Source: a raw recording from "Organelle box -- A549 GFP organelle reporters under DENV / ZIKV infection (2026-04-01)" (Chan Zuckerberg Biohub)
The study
Live A549 human lung adenocarcinoma cells, each well carrying one GFP-tagged organelle marker (SEC61B, TOMM20, EEA1 or CLTA), were imaged every 6 h on a spinning-disk confocal. Wells were uninfected or given Dengue or Zika virus. With SEC61B there are 18 uninfected, 18 Dengue and 17 Zika fields, from two wells per condition.

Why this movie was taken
It is one of many fields in a survey of organelles during infection, not chosen for what it shows. Condition: Zika virus infection. Left: GFP-SEC61B, marking endoplasmic reticulum, as a maximum projection that may not span the whole cell depth (gamma 0.7, fixed contrast; brightest parts can saturate). Right: label-free phase, one plane. Scale 0.352 µm per pixel. Only 4 frames, at 0, 6, 12 and 18 h after the first frame; filming began a few hours after virus was added, exact delay and dose not given. No channel reports which cells are infected. Cells may move, divide or detach unseen between frames. Bleaching, drift and focus are uncorrected. Fields of one well may overlap and are not independent replicates.

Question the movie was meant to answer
Do the distribution and brightness of the endoplasmic reticulum marker, or the shape and number of cells, change over 18 h in a Zika-virus well, and if so how and when?

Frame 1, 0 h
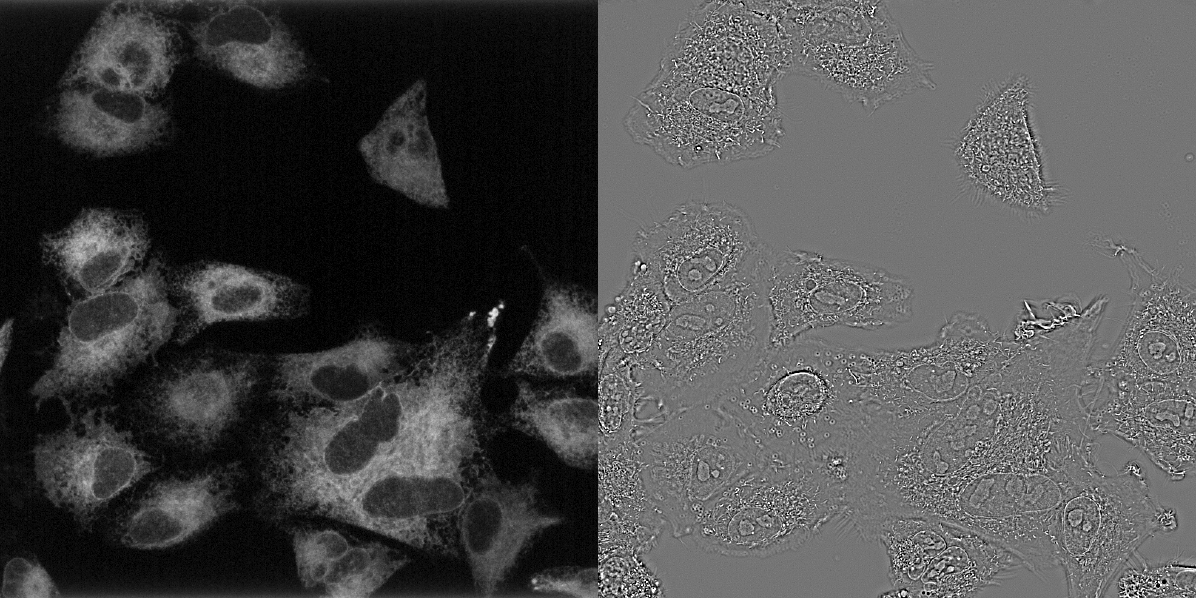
These A549 lung carcinoma cells carry their endoplasmic reticulum as one continuous membrane system, running from the nuclear envelope through dense perinuclear membrane into a peripheral network of tubules. SEC61B is a subunit of the translocon, the channel through which new secretory and membrane proteins enter the ER, so its GFP tag outlines that membrane. In other work, Zika virus translates its polyprotein at the ER and folds the membrane into replication compartments that grow, merge and converge beside the nucleus (PMC10754076); later, cells can vacuolate and die (PMC6971992). The movie asks whether such remodelling appears here over 18 h.

A few hours after virus was added, most cells still have an ordinary ER: they lie flat and spread, SEC61B rims dark nuclei, and lacy tubules reach the thin margins, with no compact juxtanuclear mass. Brightness differs between neighbours, which may only reflect expression level or thickness, and a few cells seen in phase along one margin carry almost no tag, so their ER cannot be read. One very large cell appears to hold two big nuclei, one deeply notched, probably from failed division or fusion, though two overlapping cells are possible. Intense SEC61B clumps sit inside its tapering tip, beside refractile debris that carries little tag; this is probably ER crowded into a retracting edge, and cells in uninfected wells show similar bright tips. An isolated triangular cell has a smoother ER with dark round gaps and fringing fibres, suggesting retraction. None of this identifies infection.

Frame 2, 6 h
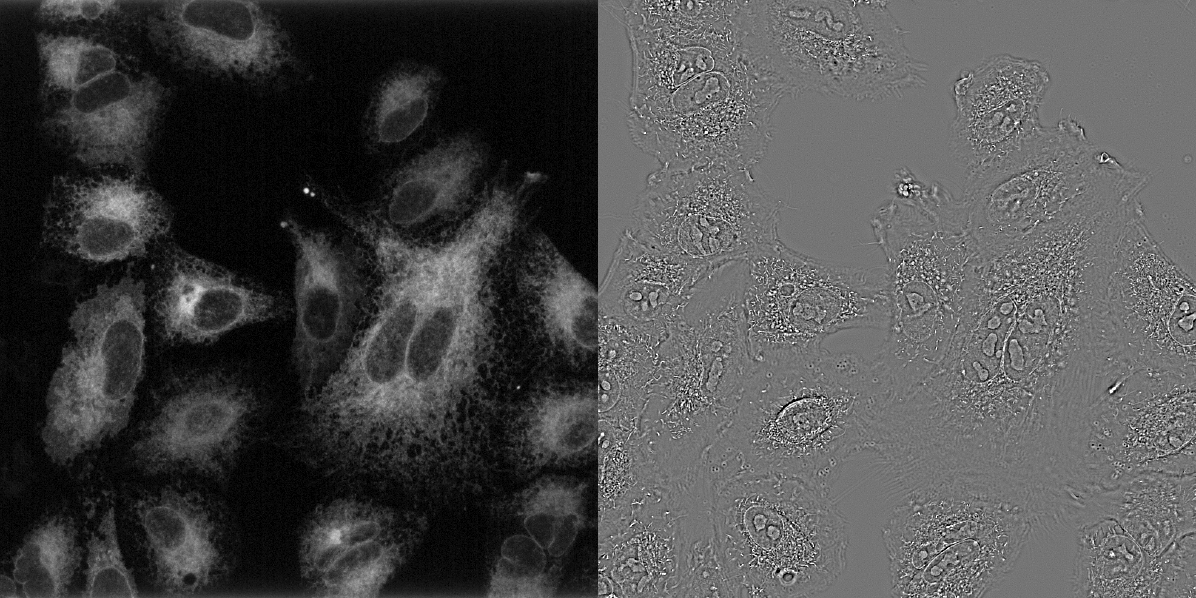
A minority of cells have now gathered part of their ER into a compact mass beside the nucleus. The clearest is the cell left of the giant one: at 0 h its SEC61B was fairly even around the nucleus, and now a dense patch presses against one side, while lacy tubules still fill its margins. The larger dark hole in that patch is probably not new: a round SEC61B-poor body, visible in phase, already lay there at 0 h, and the ER has packed in around it. A cell near the bottom has a similar, smaller focus. In other work, Zika replication compartments look like this, with SEC61B-rich ER condensing next to the nucleus (PMC7708840, PMC10754076), so these are candidates for infected cells. Uninfected cells also gather ER on one side of the nucleus, around the probable centrosome, but as a broad, graded brightening without such a compact mass.

Most neighbours keep an ordinary network. The giant cell's two nuclei now lie side by side within one shared ER, supporting a single binucleate cell, and the notch is no longer evident. Two spread cells occupy the area near the triangular cell's former position; it may have respread or divided, or others moved in, so there is no sign that it died. No widespread vacuolation or cell loss is evident.

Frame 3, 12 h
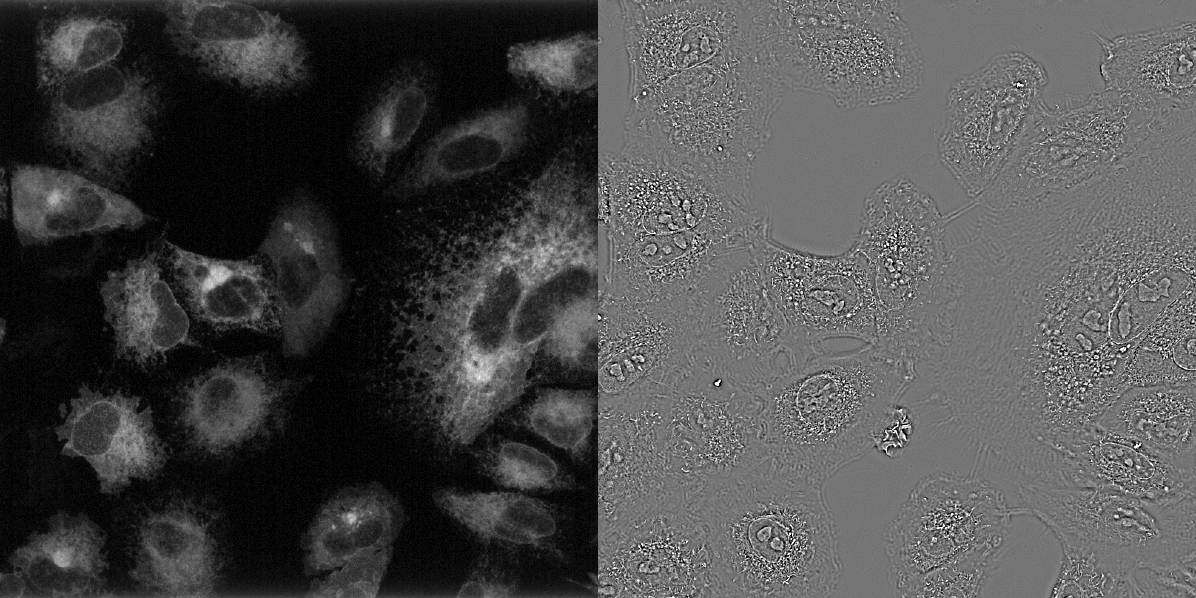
More cells have now drawn part of their ER into a compact juxtanuclear mass, about seven against two at 6 h. The cell left of the giant one keeps its patch, now denser and beside rounded SEC61B-poor gaps, and the cell near the bottom keeps its focus and has added small puncta around it, so these are not passing fluctuations. The giant cell, shifted sideways, has gained a bright focus with a dark centre at one end of its paired nuclei, while its outer network is still a sparse lace.

This staggered spread fits Zika building replication compartments at different times in different cells. Uninfected wells filmed over the same hours keep broad, graded perinuclear ER without such compact foci, and fields from a second Zika well gain them between 6 and 12 h, so centrosomal crowding alone is now less likely, although no marker shows which cells are infected. In two focus-bearing cells, including the dim one between the first candidate and the giant, SEC61B is otherwise smooth, with little resolvable network; finer packed membrane or a thicker cell could explain that, and an occasional uninfected cell is smooth too, so smoothness alone is weak evidence. Other neighbours look ordinary. A small granular body in phase, lacking obvious SEC61B, may be a dead cell's remnant, but most cells remain attached and spread.

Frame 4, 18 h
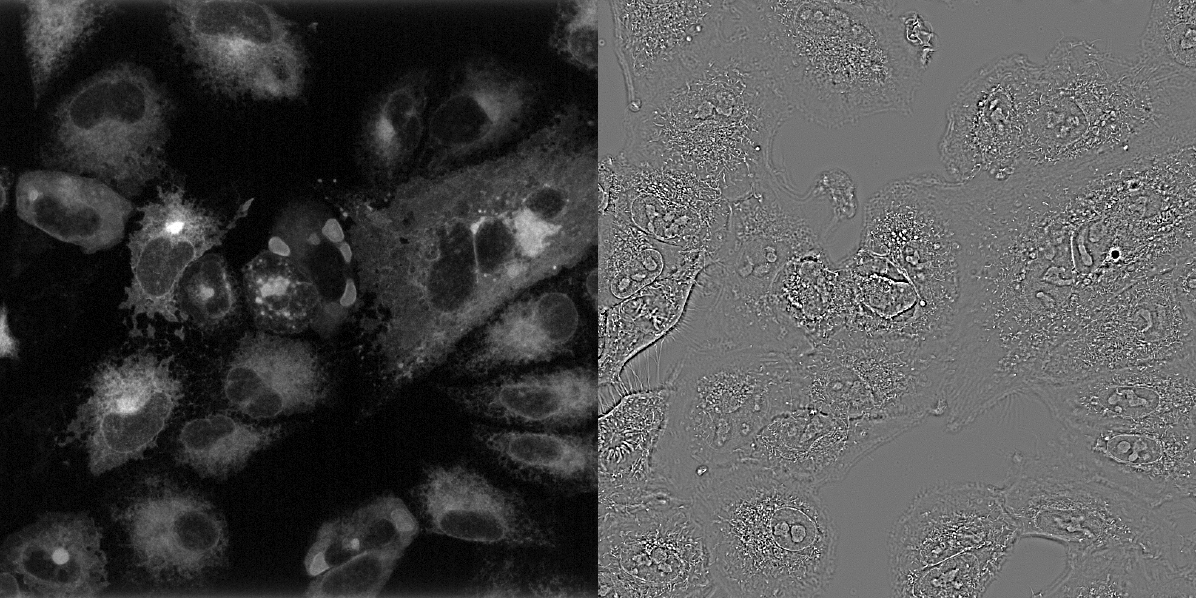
ER remodelling has spread to about ten cells and, in a few, moved beyond juxtanuclear gathering to reorganisation of the whole organelle. The giant cell has lost most of its open lace: SEC61B is now smooth and nearly continuous out to the margin. A dense mass lies against its other nucleus, not at the end where the 12 h focus sat, so the gathered ER either moved or was rebuilt. The dim cell, already smooth at 12 h, now carries several discrete rounded or crescent-shaped SEC61B bodies around a dark nuclear area. The bottom cell, which has had a focus since 6 h, has also become smooth and carries similar bodies at its edge. These may be stacked or whorled ER, though swollen fragments or tagged-protein aggregates are possible.

Beside the dim cell, two cells are now rounded and granular in phase: one has its network reduced to puncta around a central mass, the other keeps only a small compact focus and a rim. This suggests injury. One is probably the first candidate; the other's origin is unclear, since it could have divided off or moved in. The spread cell next to them has gained an intense compact focus, as has another below it, and the bottom-left focus persists as a smooth ball.

Several neighbours keep ordinary ER, and cell number has not clearly fallen. Fields from a second Zika well reach the same states, including smooth cells with rounded bodies and cells broken into puncta, while uninfected fields do not. This uneven progression therefore fits asynchronous Zika infection, although no marker shows which cells are infected and stress or tag expression could contribute.

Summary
The ER of these A549 cells is one continuous membrane, and SEC61B marks it from the nuclear envelope to the peripheral tubules. In other work, Zika virus makes its proteins there and folds the membrane into replication compartments, usually beside the nucleus (PMC10754076). At 0 h nearly all tagged cells have an ordinary perinuclear network with lacy margins. By 6 h two cells have gathered some ER into a compact juxtanuclear mass, while their outer network remains. By 12 h about seven cells have such foci, including the giant binucleate cell, and two focus-bearing cells have smooth SEC61B with little resolvable network. By 18 h about ten cells are altered, a few much more: the giant cell has replaced its lace with smooth signal and a dense mass, two others carry rounded or crescent-shaped bodies, and two adjoining cells have rounded up with little network left. Many neighbours still look ordinary. Uninfected fields show no such course and a second Zika well does, so asynchronous infection is the best reading, though nothing here identifies infected cells.

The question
Yes for distribution, in a minority of cells: foci appear by 6 h, are more numerous at 12 h, and are joined at 18 h by discrete bodies and loss of network. Three uninfected fields from two wells gain no comparable juxtanuclear foci over 18 h, whereas two fields from the second Zika well go from none at 0 h to many at 12 and 18 h. Brightness rises locally in these structures, the brightest parts gaining about a third, while the typical signal of tagged areas in this field falls by about a fifth. The other Zika fields do not share that fall, so it may reflect which cells are in view. Shape changes are limited: cells move and respread, and two round up by 18 h. Cell number does not clearly fall, and cells cover more of the field by 18 h, as in uninfected wells, although loss or division at the edges could be hidden. A few cells carry almost no tag and cannot be scored. The contrast between wells points to the virus, but linking it to individual cells needs an infection marker, and more independent wells would be needed for statistics.

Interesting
1. ER may become smooth before it forms large bodies. The dim cell is smooth with a focus at 12 h and carries rounded bodies at 18 h. The bottom cell goes from a focus in a lacy network at 6 h to smooth ER with edge bodies at 18 h, and a cell in the second Zika well appears to repeat the dim cell's course. This could be stacked or whorled membrane, which ER proteins can form when overexpressed, with or without tag-to-tag interactions (PMC2737311), or protein aggregation. Confidence is moderate for the order, low for the nature of the bodies. Filming every few minutes, then correlative electron microscopy with staining for NS3 or double-stranded RNA, would test it.

2. The binucleate cell shows a focus at one end of its paired nuclei at 12 h, then a larger mass against the other nucleus at 18 h, when its lace is lost on both sides. A mass that changes place argues against a fixed centrosomal collection. In infected HeLa cells, ER clusters merge and move toward the nucleus without needing microtubules or actin (PMC10754076), and this cell may be doing the same. The change is clear; the mechanism is a guess. Frequent filming would show whether the first focus travelled or dissolved, and a centrosome label would show whether either site is special.

3. Several strongly altered cells lie close together at 18 h, including the first candidate and its spread neighbour, which gained an intense focus later, yet other altered cells lie well apart. This could mean local spread, shared ancestry or chance. Confidence is low. A live infection reporter, neutralising antibody added after entry, and spatial statistics across independent wells would separate these.

